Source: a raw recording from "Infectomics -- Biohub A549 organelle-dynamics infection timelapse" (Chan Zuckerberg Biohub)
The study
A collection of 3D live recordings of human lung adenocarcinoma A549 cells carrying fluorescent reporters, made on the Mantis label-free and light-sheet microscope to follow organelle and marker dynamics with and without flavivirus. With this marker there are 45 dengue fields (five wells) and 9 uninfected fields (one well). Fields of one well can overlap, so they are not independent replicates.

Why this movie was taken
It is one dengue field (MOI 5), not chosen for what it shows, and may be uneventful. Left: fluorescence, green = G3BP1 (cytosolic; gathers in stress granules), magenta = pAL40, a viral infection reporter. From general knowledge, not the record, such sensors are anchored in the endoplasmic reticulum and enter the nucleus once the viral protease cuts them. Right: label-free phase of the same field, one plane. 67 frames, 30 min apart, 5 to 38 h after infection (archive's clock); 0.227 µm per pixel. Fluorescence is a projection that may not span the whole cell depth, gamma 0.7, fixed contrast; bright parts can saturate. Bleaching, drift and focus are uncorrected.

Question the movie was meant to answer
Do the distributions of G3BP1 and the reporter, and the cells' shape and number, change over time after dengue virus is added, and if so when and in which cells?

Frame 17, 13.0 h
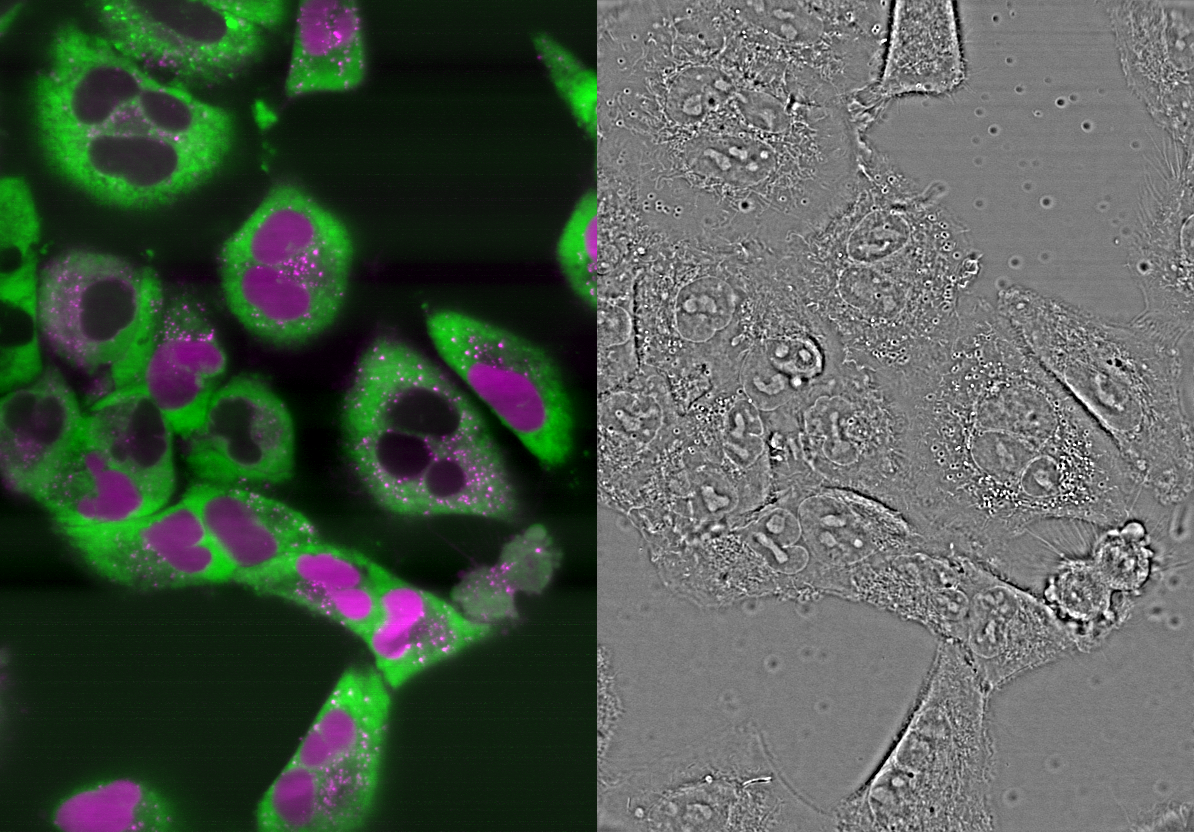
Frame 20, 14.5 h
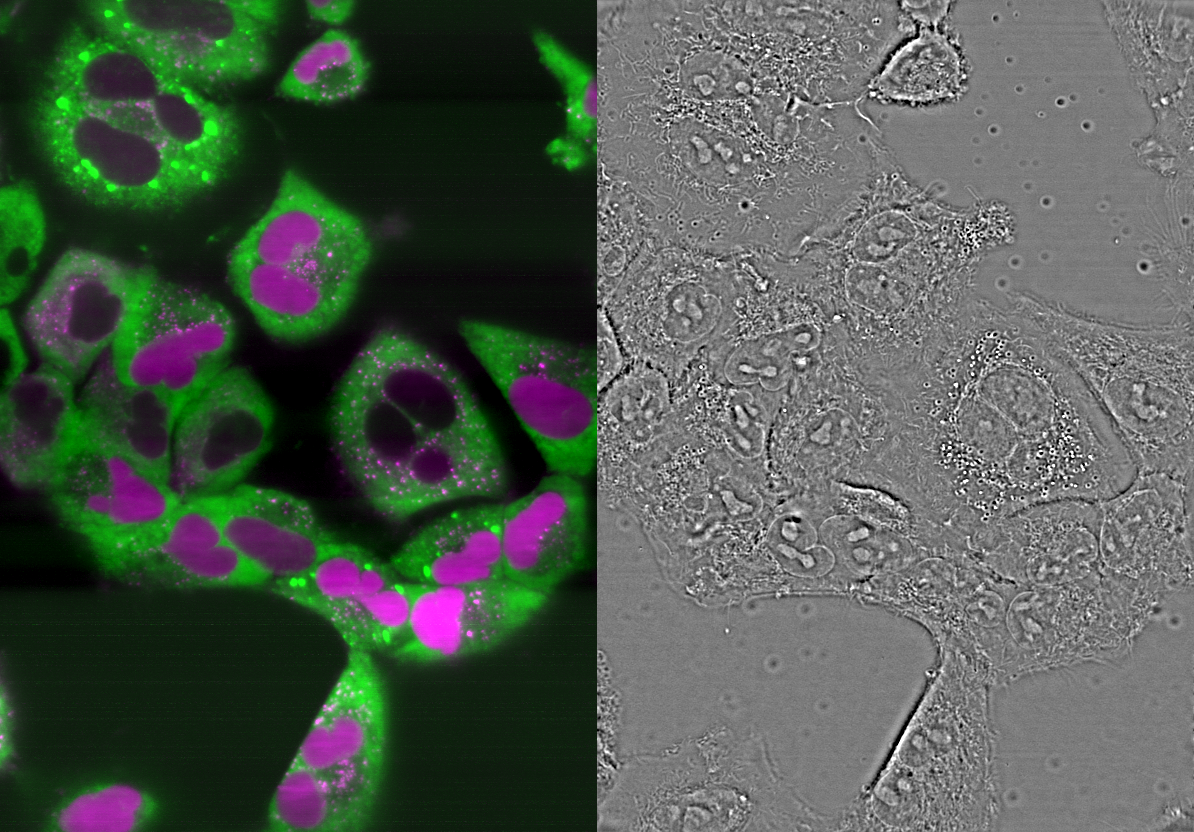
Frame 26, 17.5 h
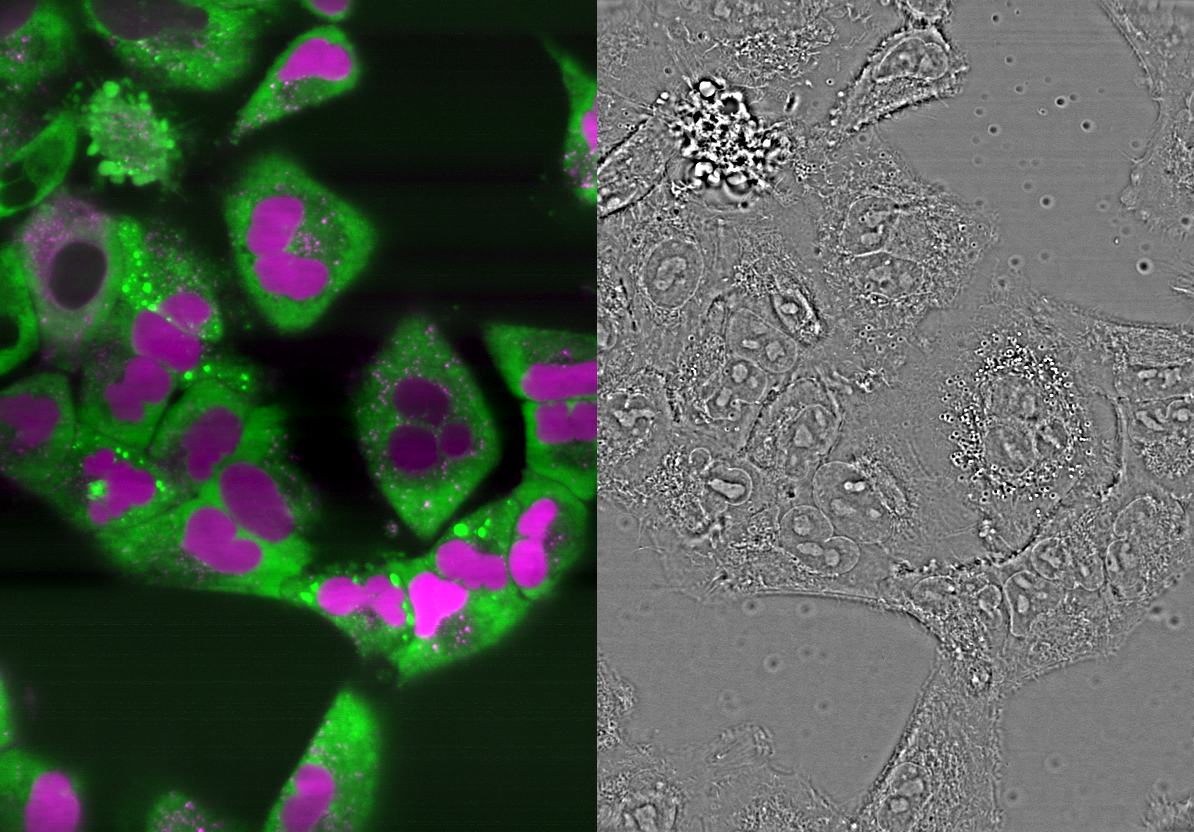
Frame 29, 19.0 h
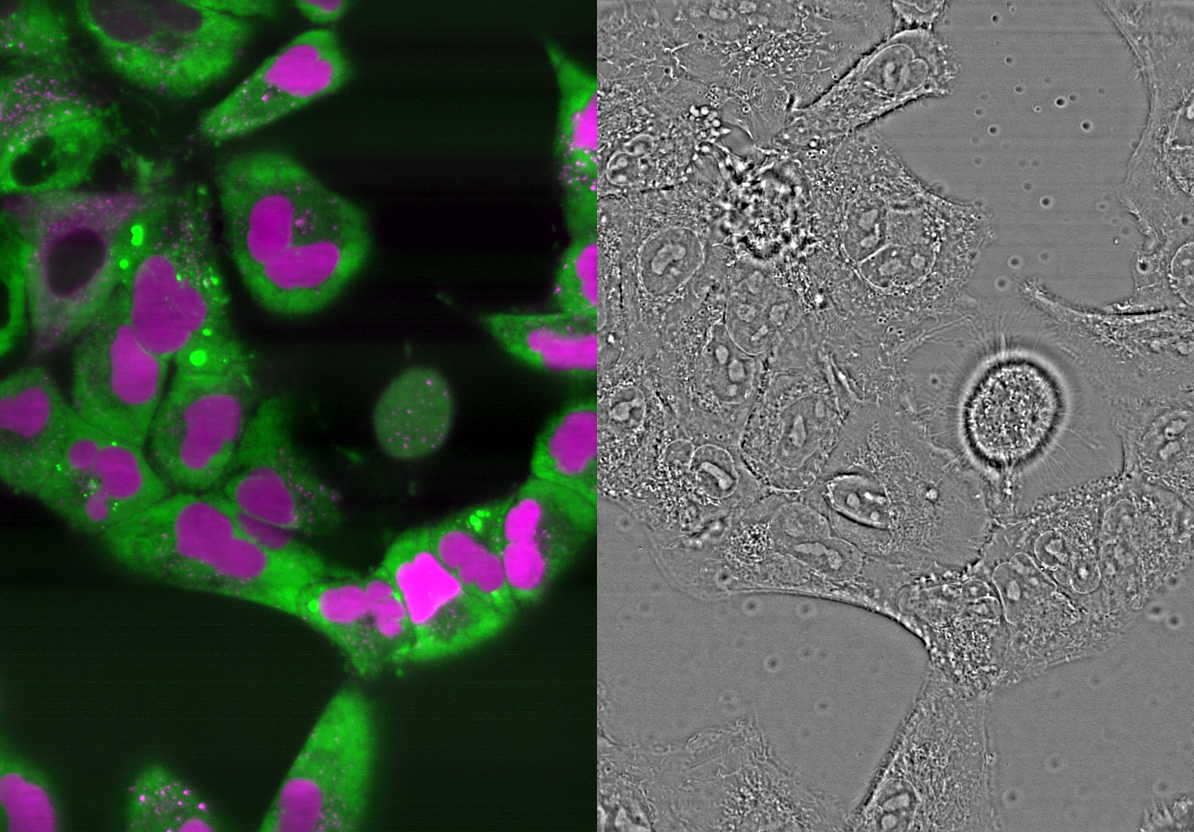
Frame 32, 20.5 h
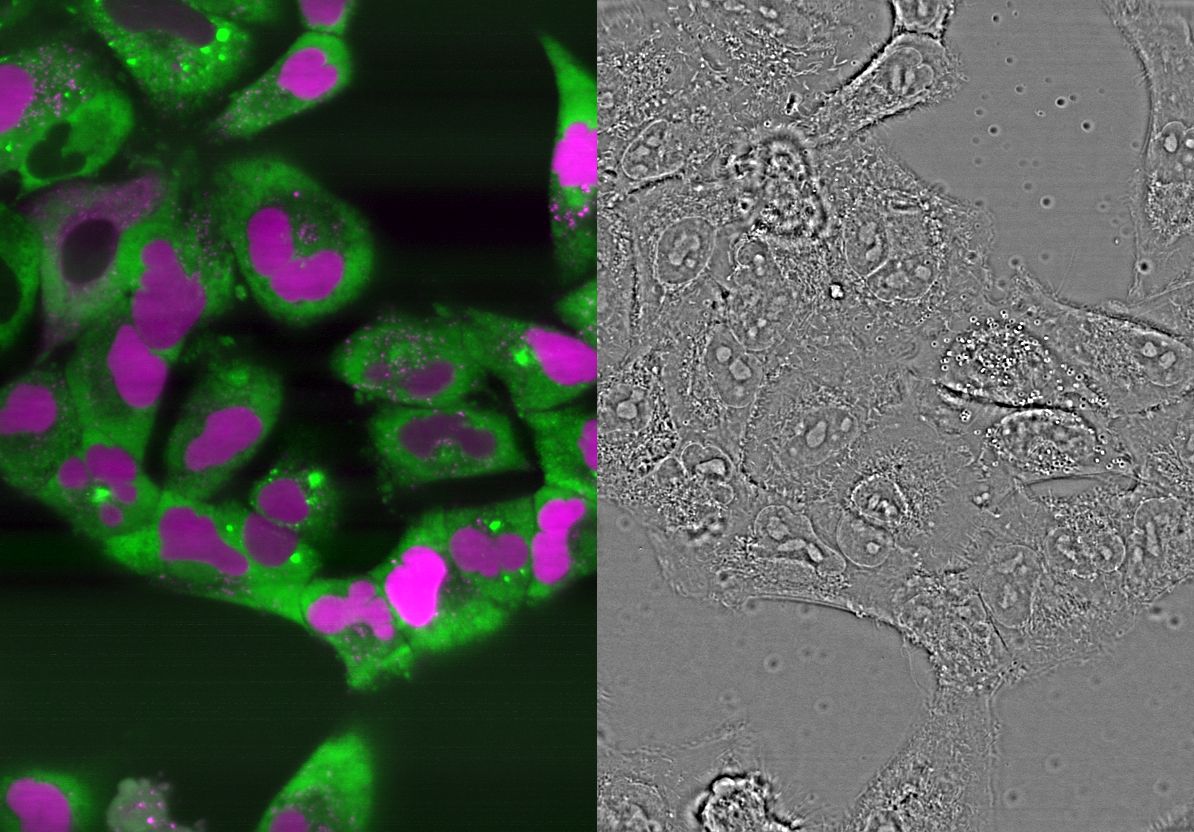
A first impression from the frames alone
The most prominent, longest-lasting G3BP1 granules form in cells with little nuclear reporter; bright cells show more transient ones. Seen: the multinucleate cell fills with large, mostly peripheral foci from about 14 h while its nuclei stay dark, and collapses by 16.5 h. The upper-edge cell is also dim, cycles large foci and collapses at 35.5 h. The bright daughters lose most of their foci by about 19 h, and the brightest-nucleus cell loses its late foci by 33.5 h. Known: flaviviruses often dampen stress granules. Inference: strong granules may mark cells that sense viral RNA and arrest translation, so they make little protease (abortive infection), while productive cells suppress granules. Stress unrelated to virus, or low sensor expression, would look the same.

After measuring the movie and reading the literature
Largest stress granules sit in few reporter-dark cells
Two cells in this dengue movie whose infection reporter stays out of the nucleus build striking stress granules, but of 11 nucleus tracks with granules lasting 6 hours or more in four dengue movies, nine were reporter-positive and only two dark, so long-lasting granules do not mark dark cells.

The decisive tests for abortive infection, viral RNA and phospho-eIF2alpha staining, cannot be run here, and a test of whether early granules delay the reporter failed for lack of cells. What follows concerns appearance, not cause.

The first reader saw real cells. A large multinucleate cell fills with G3BP1 granules at 14 h and collapses at 16.5 h, its nuclei at background reporter. A second dark cell at the upper edge forms, loses and re-forms granules from 13 h, then carries this movie's largest ones until it collapses at about 35 h. The brighter daughters lose most of theirs by about 21 h.

The rule about duration does not hold. Of 11 nucleus tracks with granules for 6 h or more in four dengue movies, nine were reporter-positive, including one B1 cell over 15 h and a 17-frame run in this movie; two were dark. Nuclear reporter did not significantly predict granule area or run from 13 h in any of the four. Two A3 cells stayed dark for hours with visible sensor and no granules.

Some measurements lean the other way. The nuclear/cytoplasmic ratio is negative with granule area in all four dengue movies, strongest in B2, though uninfected cells show -0.22 too. A3 dark tracks carry more granule area, and two window subsets reach p 0.01-0.02 uncorrected. Dark cells' largest granule more often exceeds 150 px, 38% against 15-16% here and 21% against 6-9% elsewhere, but few cells supply those frames. A weak inverse relation remains possible. Partial-depth projection, or a detector that rejects foci overlapping magenta, could contribute to it; neither could make the visible granules.

Granules are commoner in dengue movies, 23% against 6.6% of cell-frames, with only one uninfected well.

A dark nucleus may mean no protease, arrested synthesis, no infection or little sensor. B2 cells without visible sensor still develop inclusions and granules, and all three dark granule cells have sensor on the low side. One B2 cell is suggestive: large granules from 7.5 to 16.5 h, then dissolution, then a slowly filling nucleus hours later, its identity at the end followed by eye. That resembles delay rather than abortion (inference).

This pattern is described for Sendai virus in A549 G3BP1-GFP cells, and suppression of induced granules with rising viral protein for dengue in Huh7. What is left as new is about three dengue cells in two wells. Tracking sensor-positive cells in all 45 fields, matched for sensor level and size, with staining, would decide it.

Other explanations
(1) Low sensor expression. For: early cytoplasmic reporter is on the low side in all three cells (multinucleate about 0.06-0.15, upper edge 0.08-0.11, A3 median 0.118; B2 cell 0.095-0.119, B2 median 0.131); B2 cells without visible sensor later make G3BP1 inclusions and granules. Against: speckles are visible, and the values are within range. 0.2. (2) Uninfected or bystander cells under stress unrelated to virus. For: nuclei stay at background. Against: such cells not seen in two uninfected fields; bystander signalling untested. 0.2. (3) Cell size: all three are large, and large flat cells may form larger granules. Against: the large central cell has none while it is dark; size was not measured. 0.2. (4) Projection, display or analysis. A projection that misses depth could hide nuclear reporter or merge several foci into one large granule; black-point clipping blurs differences among dark nuclei; bleaching lowers late reporter; the detector rejects foci overlapping magenta, undercounting in sensor-rich cells. It cannot produce the visible granules: they persist over many frames while neighbours lack them, and green saturation is under 0.1% of pixels in sampled frames. All 67 frames were used, so no excerpting. It could produce the weak ratio trend, which also occurs in controls. Granules 0.03; size or ratio trend 0.25.

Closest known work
Nearest: PMC10695362 (opened, passages): G3BP1-GFP A549 cells filmed with a fluorescent Sendai virus plus copy-back genomes; some cells hold granules with faint viral reporter, which rises after they dissolve; some die; a few stay very low (text on Fig 7A; image not seen). Same: cell line, marker, live single cells, low reporter, delay, death. Differs: Sendai, viral-expression reporter instead of protease sensor, defective genomes added. Left as new: about three dengue cells without an added stressor, unproven. PMC5225315 (opened, passages): dengue-infected Huh7 show no granules; arsenite granules fall as NS5 signal rises; authors cite earlier few sporadic oscillating granules in dengue-infected Huh7. Same: virus, inverse relation. Differs: another cell line, induced granules. PMC13497286 (opened, passages): live G3BP1 imaging with MHV and Semliki Forest virus. PMC6613768 (abstract only): Zika disrupts arsenite granules. PMC9640912 (abstract only): live dengue protease-cleavage reporter.

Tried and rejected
A first script printed nothing. Its faster version counted edges as granules, and a top-hat detector marked nuclear rims; both dropped. The Hessian blob filter with shape limits gave all numbers; it still scores some edges and blebs, and omits most nuclei without sensor, so those were judged by eye. Tracks follow nuclei and break, so multinucleate cells count more than once. The early-granule delay test lacked cells: the one early-granular B2 track had not crossed threshold by its end at frame 40, but 10 of 55 non-granular tracks had not either.

